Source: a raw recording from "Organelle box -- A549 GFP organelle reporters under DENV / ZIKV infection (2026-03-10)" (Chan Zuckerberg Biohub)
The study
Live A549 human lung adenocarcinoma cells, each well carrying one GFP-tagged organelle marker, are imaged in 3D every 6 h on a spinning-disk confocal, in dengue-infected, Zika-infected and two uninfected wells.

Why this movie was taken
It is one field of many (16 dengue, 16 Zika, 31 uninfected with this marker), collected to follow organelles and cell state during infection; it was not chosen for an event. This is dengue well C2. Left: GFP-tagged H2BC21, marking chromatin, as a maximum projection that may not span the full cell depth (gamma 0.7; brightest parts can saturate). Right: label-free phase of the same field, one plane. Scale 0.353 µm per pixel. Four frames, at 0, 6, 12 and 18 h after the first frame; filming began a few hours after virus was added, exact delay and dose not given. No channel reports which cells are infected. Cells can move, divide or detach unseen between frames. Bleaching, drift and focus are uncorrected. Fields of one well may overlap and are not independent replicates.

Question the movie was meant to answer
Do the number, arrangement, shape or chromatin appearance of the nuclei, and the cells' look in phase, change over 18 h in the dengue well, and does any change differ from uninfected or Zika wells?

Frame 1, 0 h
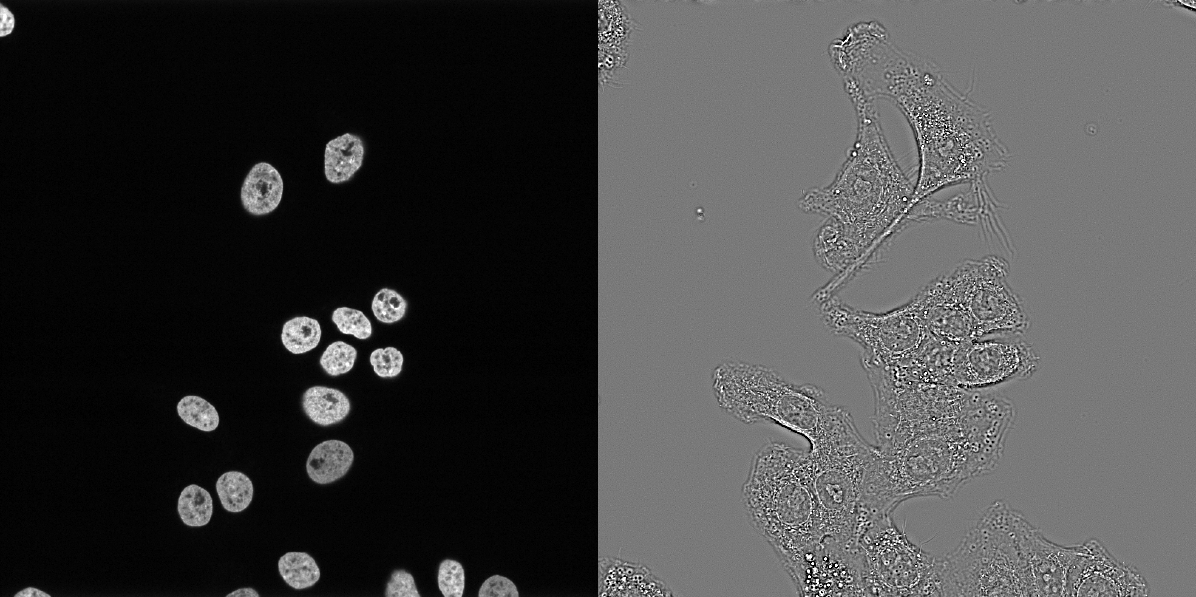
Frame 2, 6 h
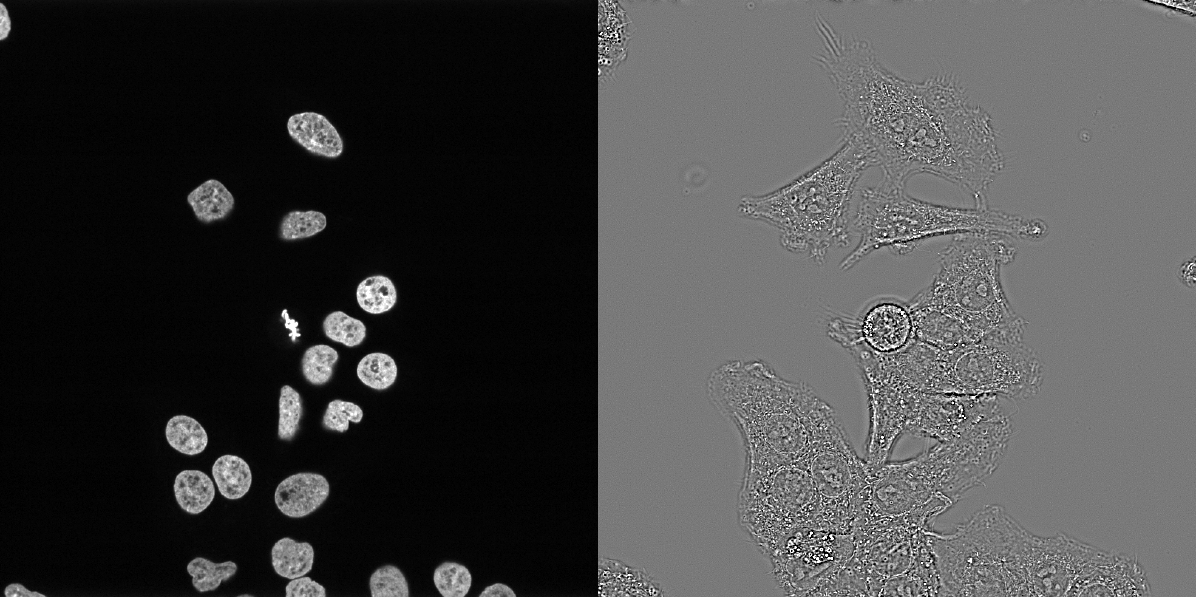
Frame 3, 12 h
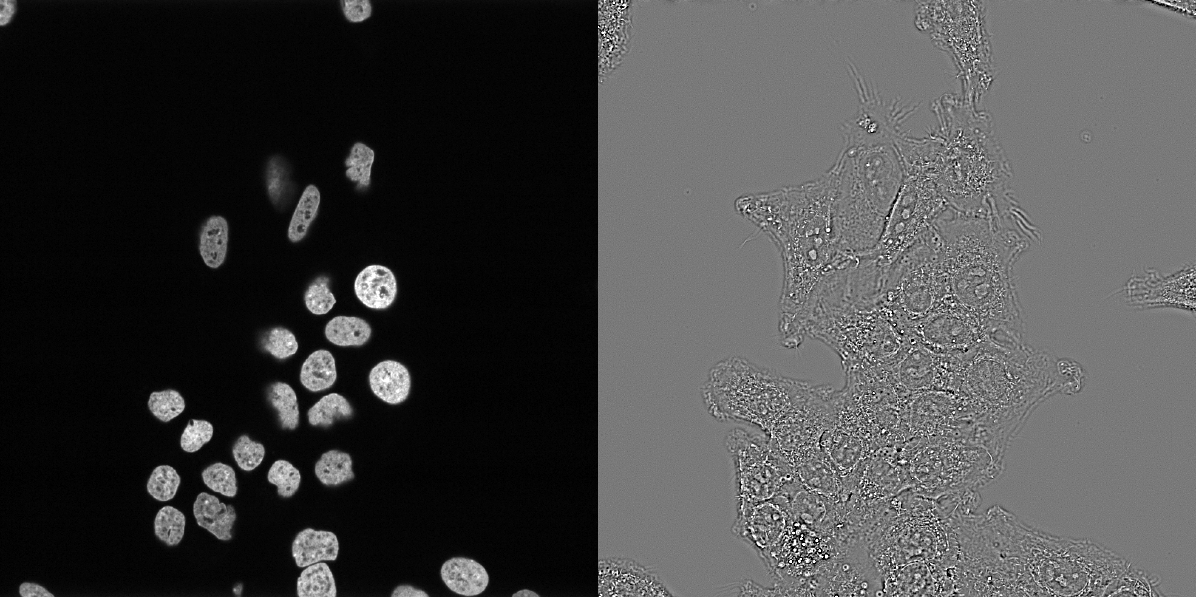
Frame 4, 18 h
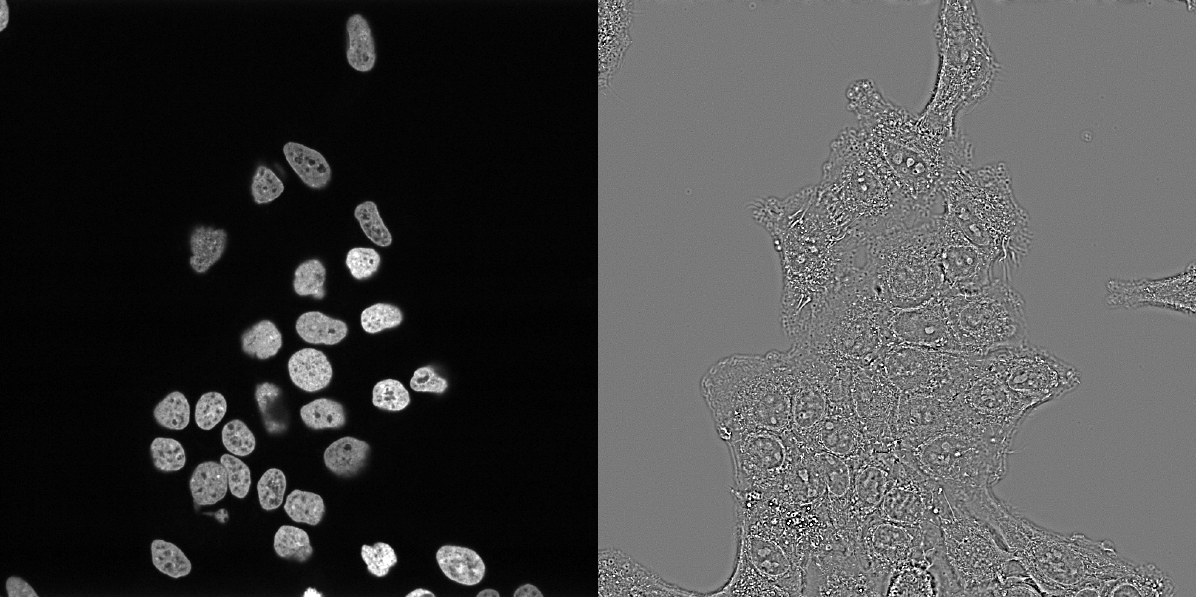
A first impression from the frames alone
A lobed nucleus beside a vesicle pack becomes round and is left with a tailed chromatin fragment. The probable same nucleus is lobed at 6 h and has a deep bite with a partly separated strip at 12 h. At 18 h it is round, with a chromatin body about 5 µm wide next to it. A thin tail on the body points to a small peak on the nucleus, and a bright chromatin focus at 12 h and 18 h weakly supports identity. A tail suggests chromatin pulled or budded from an interphase nucleus, since a lagging-chromosome micronucleus is usually compact and round. The vesicle pack moves with the nucleus and could be the indenting load; this is inference. A broken chromatin bridge would also leave a tail. The uninfected well also has a small chromatin body, so a viral cause is not implied.

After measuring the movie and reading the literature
Small tailed chromatin body beside one lobed nucleus
In one cell of one movie, a probably single misshapen nucleus was later round with a small tailed piece of chromatin beside it inside a vesicle cluster, but no frame shows that piece leaving the nucleus, and ordinary causes left over from cell division fit as well.

No frame shows chromatin leaving the nucleus, and the tests that would decide it, the raw z-stack and imaging every few minutes, cannot be run here. The tests that could be run gave no support: the gap between tail and nucleus is no brighter than normal blur (14 grey levels; blur median 11.8, 90th percentile 17.0), and summed nuclear signal rises from 92k to 104k to 116k while the body holds about 10k.

The body itself is real. In one cell of one movie, at 18 h, a chromatin body 8.4 by 5.0 µm including a thin tail lies inside a vesicle pack beside a rounder nucleus. The probable same nucleus is three-lobed at 6 h and notched with a side strip at 12 h. Matching all nuclei between frames picks both links, but by small margins. It is the dimmest local nucleus at 6 and 12 h, yet only third dimmest at 18 h; its bright focus leads locally at 12 and 18 h, not at 6 h.

A maximum projection could place a body from another depth or cell beside this nucleus, or miss a link, and six-hour gaps could hide a division. A second small chromatin body, missed by the first reader, is already below the pack at 12 h, cut by the frame edge.

The vesicle load has mixed evidence. The main concavity at 6 h faces the pack, and the same test finds a visible case, one round inclusion in a nuclear bite in the Zika field. But the main 12 h notch faces away, the nucleus moved 58 px past a pack that moved 13, and over 515 nucleus-frames shape did not follow granularity (Spearman -0.03).

The sequence recurs in 0 of 5 other movies; 1 of 5, in the same dengue well, has a faint, defocused look-alike beside a vesicle cluster and later a thread, probably a bridge, between two nuclei. Irregular nuclei are no commoner in the dengue fields (0.10) than in uninfected ones (0.11), though higher in the one Zika field opened (0.23).

The nearest paper opened, PMC3206950, shows stalked micronuclei from interphase budding; PMC2851613 shows both budding and bridge origins. What is left as new is the place inside a vesicle pack, in one cell. I read it as an ordinary micronucleus or bud, origin open, with division slightly favoured.

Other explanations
1) Interphase budding or herniation (about 35%). For: lobes, then notch and strip, then body; peak faces tail; documented elsewhere. Against: no tether above blur, no loss of signal, 6 h gaps.
2) Vesicle pack as the indenting load that caused budding (about 12%, a part of rival 1). For: the largest concavity at 6 h faces the pack (phase granularity at the 81st percentile of the ring), as do smaller ones at 12 h (88th) and 18 h (89th); the same test finds a visible positive case, a single round inclusion in a nuclear bite in ZIKV_5 frame 2 (95th). Against: the largest 12 h notch faces away (34th); the pack barely moved while the nucleus passed it; across 515 nucleus-frames in 6 movies, solidity and neighbouring granularity are uncorrelated (Spearman -0.03, p 0.47). That last test repeats nuclei over time and also counts rounded cell edges, so it is blunt. Low-solidity fraction is slightly higher beside granular cytoplasm in each group (dengue 0.12 of 25 vs 0.10 overall, uninfected 0.13 of 52 vs 0.11, Zika 0.35 of 20 vs 0.23), without a test of significance.
3) Body from another cell, or the 12 h body moved in (about 12%). For: crowding, no membrane marker, body at 12 h. Against: a 27 µm move, about three times that of the pack.
4) Dengue effect (under 10%, not exclusive). Low-solidity nuclei: dengue 0.10 of 133, uninfected 0.11 of 289, Zika 0.23 of 93 nucleus-frames. One well per virus, no infection marker; the only look-alike is in the dengue well.
5) Imaging artefact producing the body (under 3%).

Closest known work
Nearest: PMC3206950 (opened at passages): interphase nuclear budding gives micronuclei joined to the nucleus by a thin chromatin stalk, coupled to membrane blebbing, COLO 320DM cells. Same: stalked body beside an interphase nucleus. Differs: blebs rather than a vesicle pack, and time-lapse and lamin B1 shown. Left as new here: only the place inside a vesicle pack, in one cell.
PMC2851613 (opened): HeLa H2B-GFP under hydroxyurea; 29% of buds from bridges, 43% long after mitosis, few turned into micronuclei. Same: H2B live imaging, both origins. Differs: drug, no vesicles.
PMC10120019 (opened at passages): lipid droplets indent hepatocyte nuclei. Same: inclusions deform nuclei. Differs: no chromatin fragment in the passages read; it cites an Ivanovska preprint on droplets causing rupture, not found by my search.
PMC7347108 (opened at passages): bridges last about 10 h, break by actomyosin force, leave stubs. Same: explains a tail or peak. Differs: bridges were watched.
PMC8928808, PMC13761373 (search abstracts only): curvature-driven rupture; blebs as herniations.

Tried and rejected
Tether: the bottleneck to the nucleus (16) exceeds that to other neighbours (8.5, 6.5), but the blur control removed it. Mass budget: no loss. Small-body search recovered the known body and the DENV_10 case, otherwise mitotic plates, defocused nuclei and debris; it misses bodies touching a nucleus, which were sought by eye. Granularity against shape: no correlation. Contact-side test: mixed. Identity by matching: favours the links, small margin. Projection and excerpting: a maximum projection could lay a body from another depth or cell next to this nucleus, hide a link outside the projected slices, blur the peak, and shift summed signal; 6 h sampling could hide a mitosis. None would create the sharp body itself.

